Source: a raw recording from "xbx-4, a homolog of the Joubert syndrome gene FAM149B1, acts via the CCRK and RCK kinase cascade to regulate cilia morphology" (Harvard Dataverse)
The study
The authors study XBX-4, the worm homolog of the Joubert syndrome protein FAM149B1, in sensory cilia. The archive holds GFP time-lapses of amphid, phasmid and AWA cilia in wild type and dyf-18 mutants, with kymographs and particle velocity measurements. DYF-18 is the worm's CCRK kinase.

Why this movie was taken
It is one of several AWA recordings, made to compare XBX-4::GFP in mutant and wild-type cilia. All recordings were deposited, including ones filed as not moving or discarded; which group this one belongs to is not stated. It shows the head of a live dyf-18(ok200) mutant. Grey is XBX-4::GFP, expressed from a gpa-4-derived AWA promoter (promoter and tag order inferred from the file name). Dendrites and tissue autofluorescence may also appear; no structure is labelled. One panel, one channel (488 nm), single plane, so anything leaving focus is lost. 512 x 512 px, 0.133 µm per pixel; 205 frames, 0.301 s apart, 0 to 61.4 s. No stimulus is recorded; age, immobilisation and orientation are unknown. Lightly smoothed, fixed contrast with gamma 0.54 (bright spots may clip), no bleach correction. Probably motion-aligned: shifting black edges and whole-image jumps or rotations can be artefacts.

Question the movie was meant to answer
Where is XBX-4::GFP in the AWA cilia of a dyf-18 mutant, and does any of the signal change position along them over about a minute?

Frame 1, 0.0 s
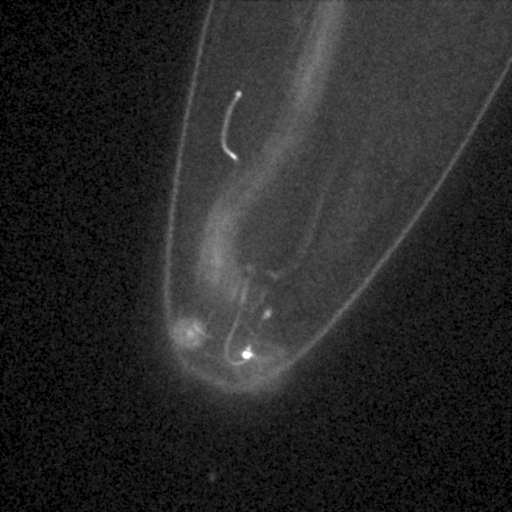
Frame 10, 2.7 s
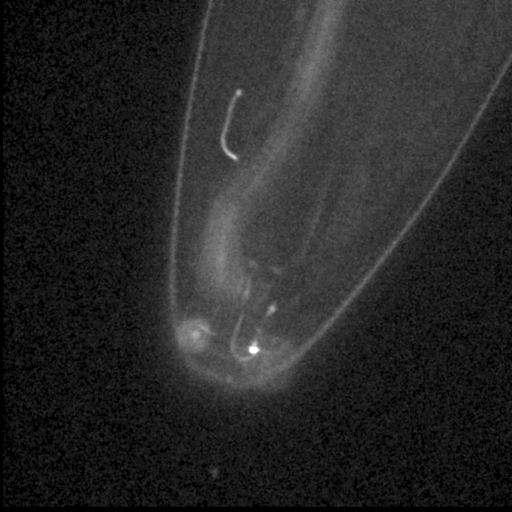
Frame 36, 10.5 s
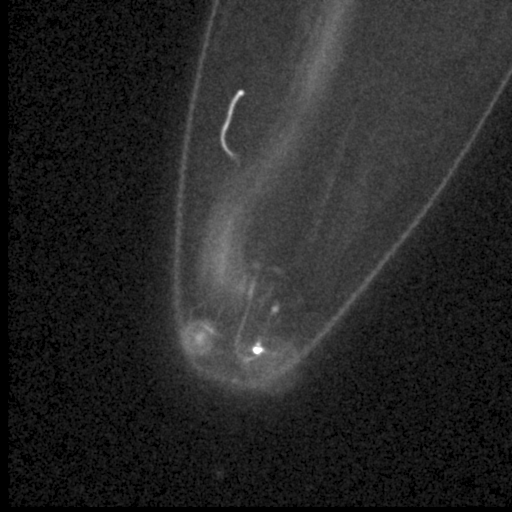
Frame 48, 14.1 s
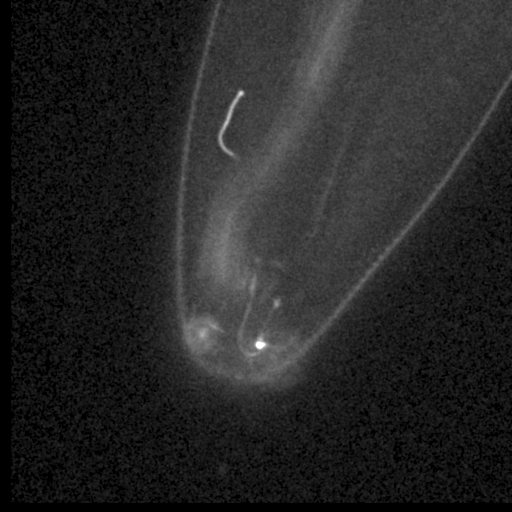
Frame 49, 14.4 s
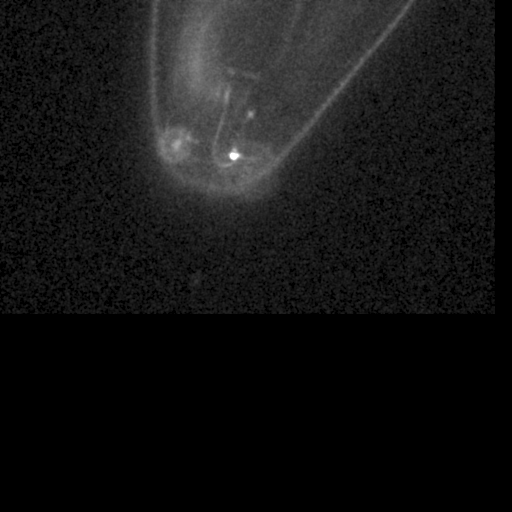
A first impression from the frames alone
A bright 9-10 µm XBX-4 rod stands alone far behind the nose with no visible dendrite leading to it. The rod is labelled along its whole length, much more strongly than the hook's shaft, and carries a compact knob at its posterior end. Whenever it is in view it is present, yet no fainter process joins either end, although a dendrite-like trace is visible elsewhere in the same plane. AWA cilia normally sit at the nose. The rod could be the second AWA's cilium on a dendrite that failed to reach or hold the nose, an ectopic cilium, a cilium in another cell that expresses the promoter, or a filament-like assembly of overexpressed XBX-4 in a cell.

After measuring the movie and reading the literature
A cilium-like rod far behind the worm's nose
In one of the six movies examined, a bright, bent, cilium-sized filament sits about 32 to 41 micrometres behind a mutant worm's nose with no attached process visible in the imaged plane; it may be a misplaced sensory cilium, a defect known in other mutants, but what it is was not tested.

The tests that would say what this rod is - membrane, base and axoneme markers, a z-stack, and counts in many worms - cannot be run on these files. What follows is an observation in 1 animal, with its cause untested.

Amphid neurons such as AWA normally end in cilia at the nose (established knowledge). In this dyf-18 head a bent filament lies between cuticle and pharynx. It is real: it was found in 157 of 157 frames where its position falls inside the image, is plain in single frames without averaging, and is missing in frames 49-95 and 187 only because alignment moved it out of view. It measures 9.8 µm along its curve, usually has a compact posterior knob, and spans about 32 to 41 µm from the nose tip. Brightness shifts between its ends, as expected if it is tilted through focus, and the knob is not the brightest point in every frame.

No process is seen joining it. In an average registered on the rod, a straight process 1-4 µm behind the knob at 1-2% of rod brightness would have been recovered; none was. Averaging could blur a bending process, and a single plane misses a tilted one. The anterior side, against the pharynx, was not tested. In other movies the dendrite fades into background about 8-12 µm behind the base, so lack of a long trail is ordinary; the lack of a bright base and taper right behind the knob is not.

None of five other movies (about two dyf-18 fields, two wild-type animals) contains an isolated rod. One dyf-18 worm has a bright blob roughly 30 µm behind the nose, but thin processes join it forward. In this movie the nose holds only a small bright spot and faint lines, some perhaps mouth cuticle. That favours, without proving, a misplaced cilium, perhaps AWA's (about 50%). A severed fragment, another cell's cilium, an XBX-4 filament or unrelated fluorescent material remain. Bleaching does not support GFP: rod and pharynx both fell 17%.

Misplaced cilia on short dendrites are known: phasmids in septin and tctn-1;nphp-4 mutants, amphid dendrites in dex-1, dyf-7 and grdn-1 as summarised in a check. Work from the same laboratory on dyf-18 and AWA describes ciliary shape in the passages read. The source paper could not be opened, and its record does not mention the rod.

If it is a displaced cilium, it is a new case of a known kind, seen once; nothing here ties it to loss of dyf-18.

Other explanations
1. Severed cilium or dendrite-tip fragment, free or engulfed: about 15%. For: nothing attached within 1-4 µm in plane. Against: neat shape, no other debris beside it.
2. Cilium of another cell expressing the promoter off-target: about 12%. For: leaky or mosaic expression is common (established knowledge). Against: I know of no ciliated ending normally there; cell identity untested.
3. Filament assembled from overexpressed XBX-4::GFP: about 10%. For: fairly even labelling. Against: no such filament in 0 of 5 other movies' worms (none found); one-ended knob.
4. Not transgene signal (autofluorescent material, filamentous bacterium or debris): about 12%. For: the in-focus rod maximum fell 17% from frames 1-48 to 131-165, the same as the pharynx (0.197 to 0.164), so bleaching does not mark it as GFP; focus changes confound this. Against: it stays with the tissue, is in focus near the plane of the cuticle edges, and is absent from the five others. No transgene-free worm is available.
5. Imaging or alignment artefact: under 1%. Single frames show it without averaging; it is lost only when shifted off the image.
An ordinary dendrite leaving the plane is compatible with the first account and is not excluded.

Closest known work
Nearest: PMC12632803 (opened, passages): septin mutants have phasmid cilia displaced to ectopic places because dendrites are short; amphids look normal there. It summarises short amphid dendrites in dex-1, dyf-7 and grdn-1 and short phasmid dendrites in mksr-2;nphp-4. Same: cilia away from their usual place. Differs: other genes, mostly tail, counted, dendrite visible. What would be left as new is only a possible head case in a dyf-18 worm, seen once.
PMC4635004 (opened, passages): tctn-1;nphp-4 phasmid cilia mispositioned at ends of short dendrites; differs in genes and neuron.
PMC8544517 (opened, passages): dig-1 BAG dendrites break, usually leaving a bright remnant at the nose; dyf-7 loss detaches amphid neurons. Differs in neuron and gene, and the remnant stays at the nose.
PMC6400498 (opened, passages): amphid dendrite tips detach in dyf-7 and related embryos, sometimes on one side; no dyf-18.
PMC9391949 (opened, passages): AWA with gpa-4Δ6p::myr-gfp in dyf-18(ok200) combined with dyf-5(XS) and cdkl-1; ciliary shape, no displaced cilium in the passages read.
PMC13126320 (opened, passages): xbx-4 behaviour; cites AWA ciliary changes, nothing on position in the passages read.

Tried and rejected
First-crop rod length: upper edge cut off the knob; remeasured in a check. Component scan a check failed on a library name; rerun in a check. Bleaching as a test of GFP identity: uninformative, same 17% fall as pharynx. A cross-movie bleaching comparison and a test of rod bending against body movement returned no output; nothing is claimed from them. Particle movement on the rod: the intensity map is dominated by focus changes; none claimed. Ring-search excess 0.0043 near the pharynx: not supported as a process by the straight-line test. Repeated frames rejected; clipping rejected for the shaft only.

